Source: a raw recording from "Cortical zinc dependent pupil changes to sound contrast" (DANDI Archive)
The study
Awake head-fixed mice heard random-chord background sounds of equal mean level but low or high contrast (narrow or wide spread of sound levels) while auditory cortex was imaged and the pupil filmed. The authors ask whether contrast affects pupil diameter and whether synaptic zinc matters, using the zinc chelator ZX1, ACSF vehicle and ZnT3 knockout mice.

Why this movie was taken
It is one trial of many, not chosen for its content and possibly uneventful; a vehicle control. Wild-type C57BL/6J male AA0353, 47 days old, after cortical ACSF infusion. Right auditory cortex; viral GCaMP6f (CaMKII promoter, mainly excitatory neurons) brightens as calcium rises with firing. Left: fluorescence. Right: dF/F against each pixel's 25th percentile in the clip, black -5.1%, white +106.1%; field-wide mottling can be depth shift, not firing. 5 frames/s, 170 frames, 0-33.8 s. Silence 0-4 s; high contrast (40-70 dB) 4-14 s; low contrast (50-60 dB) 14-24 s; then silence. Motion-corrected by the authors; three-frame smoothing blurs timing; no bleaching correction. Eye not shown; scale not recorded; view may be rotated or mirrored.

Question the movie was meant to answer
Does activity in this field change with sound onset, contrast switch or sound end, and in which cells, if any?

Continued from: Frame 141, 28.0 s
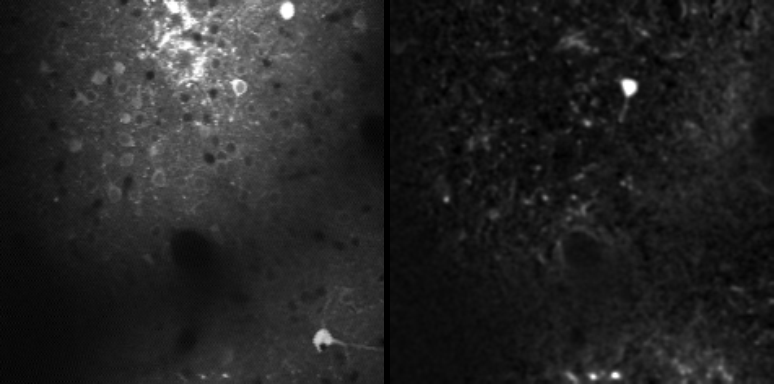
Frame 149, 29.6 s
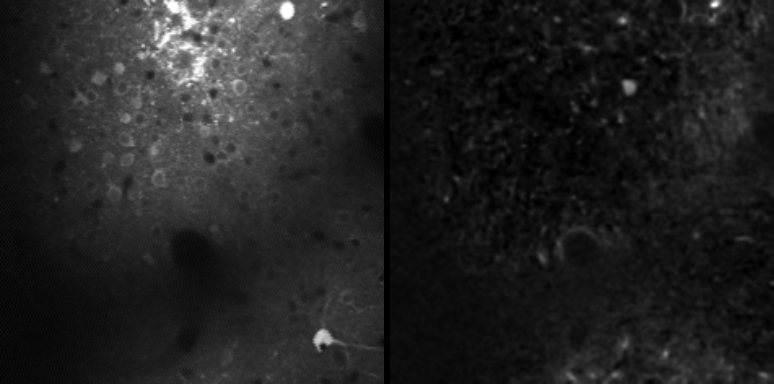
The excitatory neuron beside the bright neuropil keeps clearing calcium, with no sign of a second burst. Its soma drops below the dF/F display limit by about 28.8 s and declines smoothly to an intermediate level by 29.6 s, while its raw ring dims in place. This tail is slow for GCaMP6f after a few spikes, so the burst probably brought in a large calcium load, or a few later spikes slow the recovery. Its dendrite is reduced to a short segment by 28.6 s.

The fibres and puncta above the large vessel peak together at 28.2 s and are nearly lost by 28.6 s. Brief axonal or dendritic activity is possible, but such scattered structures changing together favour a momentary depth shift. The lower-edge puncta fade later, between 28.8 and 29.4 s, while the vessel rim persists, so focus hasn't fully returned. A short structure near the upper filled cell brightens by 29.4 s, in raw fluorescence too. The other labelled somata remain quiet.

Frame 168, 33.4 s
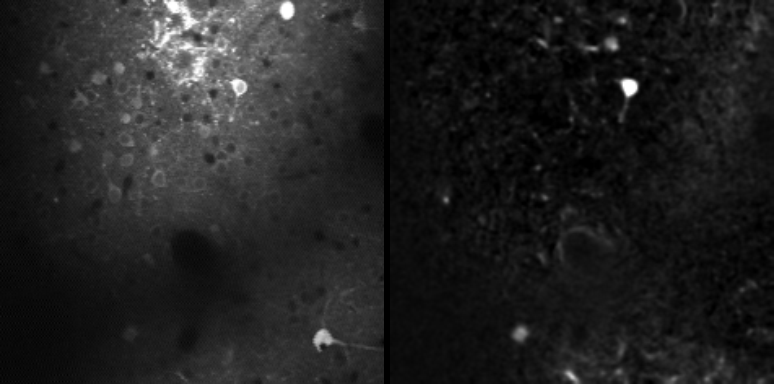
The excitatory neuron beside the bright neuropil fires a probable second burst more than eight seconds after sound end, so its activity looks spontaneous. Its soma sinks to about 20% above baseline by 31.6 s. By 32.2 s it is a bright ring with its descending dendrite and a short side process, and it exceeds the dF/F limit at 32.8 and 33.4 s. Its raw ring brightens in place, again favouring calcium entry over defocus, and regains the level of the first burst in steps, as repeated firing would allow.

The beaded fibre doesn't return with this burst, so the earlier co-activation wasn't a fixed pairing. Instead, puncta beside the neuron at 30.2 s give way to a long fibre farther out at 31.6 s, which fades as the soma rises. Fibres above the vessel, where the curved fibre stood in the opening silence, also appear only briefly at 31.6 s; a returning depth or passing axonal activity could explain both.

The soma below the vessel, active in the opening silence, rises again from 30.8 s, and another near the bright neuropil rises by 31.6 s; both stay raised. Their staggered timing suggests independent firing, though focus may contribute. Most labelled somata stay quiet.

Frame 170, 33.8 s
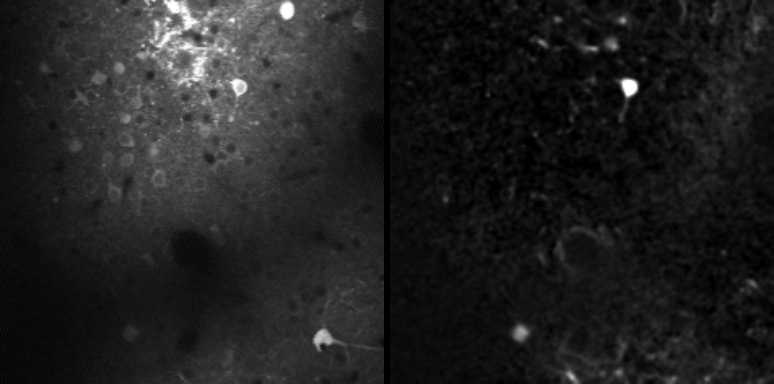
The excitatory neuron beside the bright neuropil ends the trial with its calcium still high. Its raw ring holds its peak level to 33.8 s, so clearance has not begun, and its descending dendrite is almost unchanged over these frames; continued firing explains this best. The soma below the vessel is still climbing slightly and the one near the bright neuropil stays raised. Several puncta fade among the labelled somata and on the sparsely labelled side as a faint curved structure emerges near the lower edge, so some depth shift probably continues.

Over the whole trial, no shared somatic response follows sound onset, the contrast switch or sound end. Single structures do change at those moments: the lower filled neuron bursts at onset, one small body beside the vessel flashes at the switch, and the edge neuron starts to decline at sound end. Each happened once, so chance isn't excluded. The strongest later firing comes from one neuron in the final silence. Weak or inconsistent responses could still be missed in one drifting, smoothed trial, and this vehicle recording alone can't test zinc's role.

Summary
In auditory cortex, sound reaches excitatory neurons through thalamic and local input, while inhibition and neuromodulators set their gain. Spikes admit calcium, which GCaMP6f reports. Here activity was sparse and poorly synchronised. In the opening silence a few somata were raised, and they turned down from about 3.4-3.8 s. The lower filled neuron then brightened through soma and dendrites, peaking at 4.0-4.2 s and clearing thin processes first, as a burst would. During high contrast, two neighbouring parts of the bright neuropil lit in turn, near 8.2 and 12.0 s. A small body beside the vessel flashed at 14.0-14.8 s. An edge neuron rose from about 16.4 s, held a plateau and declined from about 23.9 s. A thin process flashed at 25.8-26.0 s. At 27.2 s the neuron beside the bright neuropil fired strongly with a neighbour and about twenty surrounding structures, cleared calcium over several seconds, then fired again by 32.2 s. Probable depth drift, largest in the first seconds, complicates fine structures most.

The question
The movie answers only partly. No shared somatic response is visible at sound onset, the contrast switch (14.0 s) or sound end (24.0 s), so a strong, field-wide response is unlikely in this trial. Single candidates exist. At onset, the lower filled neuron's rise starts at about 3.9-4.0 s; the part seen at 3.8 s is largely smoothing, and surrounding cell bodies stay in focus, so it is probably firing, but whether sound preceded it can't be resolved. One punctum among the labelled somata climbs from 4.4 s, stays raised through both contrasts and fades around sound end. At the switch, one small body beside the vessel flashes, yet it brightens again near 16.8 s without a switch. At sound end, the edge neuron turns down within about a frame, though it rose over two seconds after the switch. The strongest bursts, at 27.2 and 32.2 s, follow sound end by over three and eight seconds. Each candidate occurs once, so repeated trials are needed, and one vehicle trial cannot test zinc.

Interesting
1. Sudden local brightenings are several times rarer during sound than in the silence before and after it, and the repeatedly bursting neuron and the soma below the vessel are active at both ends of the trial. Sound could suppress spontaneous firing, perhaps through inhibition, but drift was also greater at the start, the somata began to fall before the sound, and two other vehicle mice did not clearly share the pattern. My confidence is low. Repeated sound and silent trials with volumetric imaging, plus a calcium-independent red marker, would test it.

2. The ring and adjoining patch in the bright neuropil activate separately (8.2 and 12.0 s), the ring from one side to the other, and the patch area lights again in the 27.2 s event. This could be compartmentalised dendritic calcium or glial signalling. I am moderately confident that the events are local, but not of their source. Sparse labelling, cell-type-specific indicators and faster imaging would separate these.

3. The large vessel's dark outline narrows by about 7% between the sound period and the final silence, beginning before sound end, and a second dark vessel-like area shrinks similarly. The recorded pupil radius falls to about 87-91% by the end, so vessels may be constricting as arousal drops; in other work, locomotion dilates cortical arteries (PMC7556878). Drift could also do it. My confidence is low. Dextran-filled vessels imaged at several depths, with pupil and locomotion tracking, would test it.

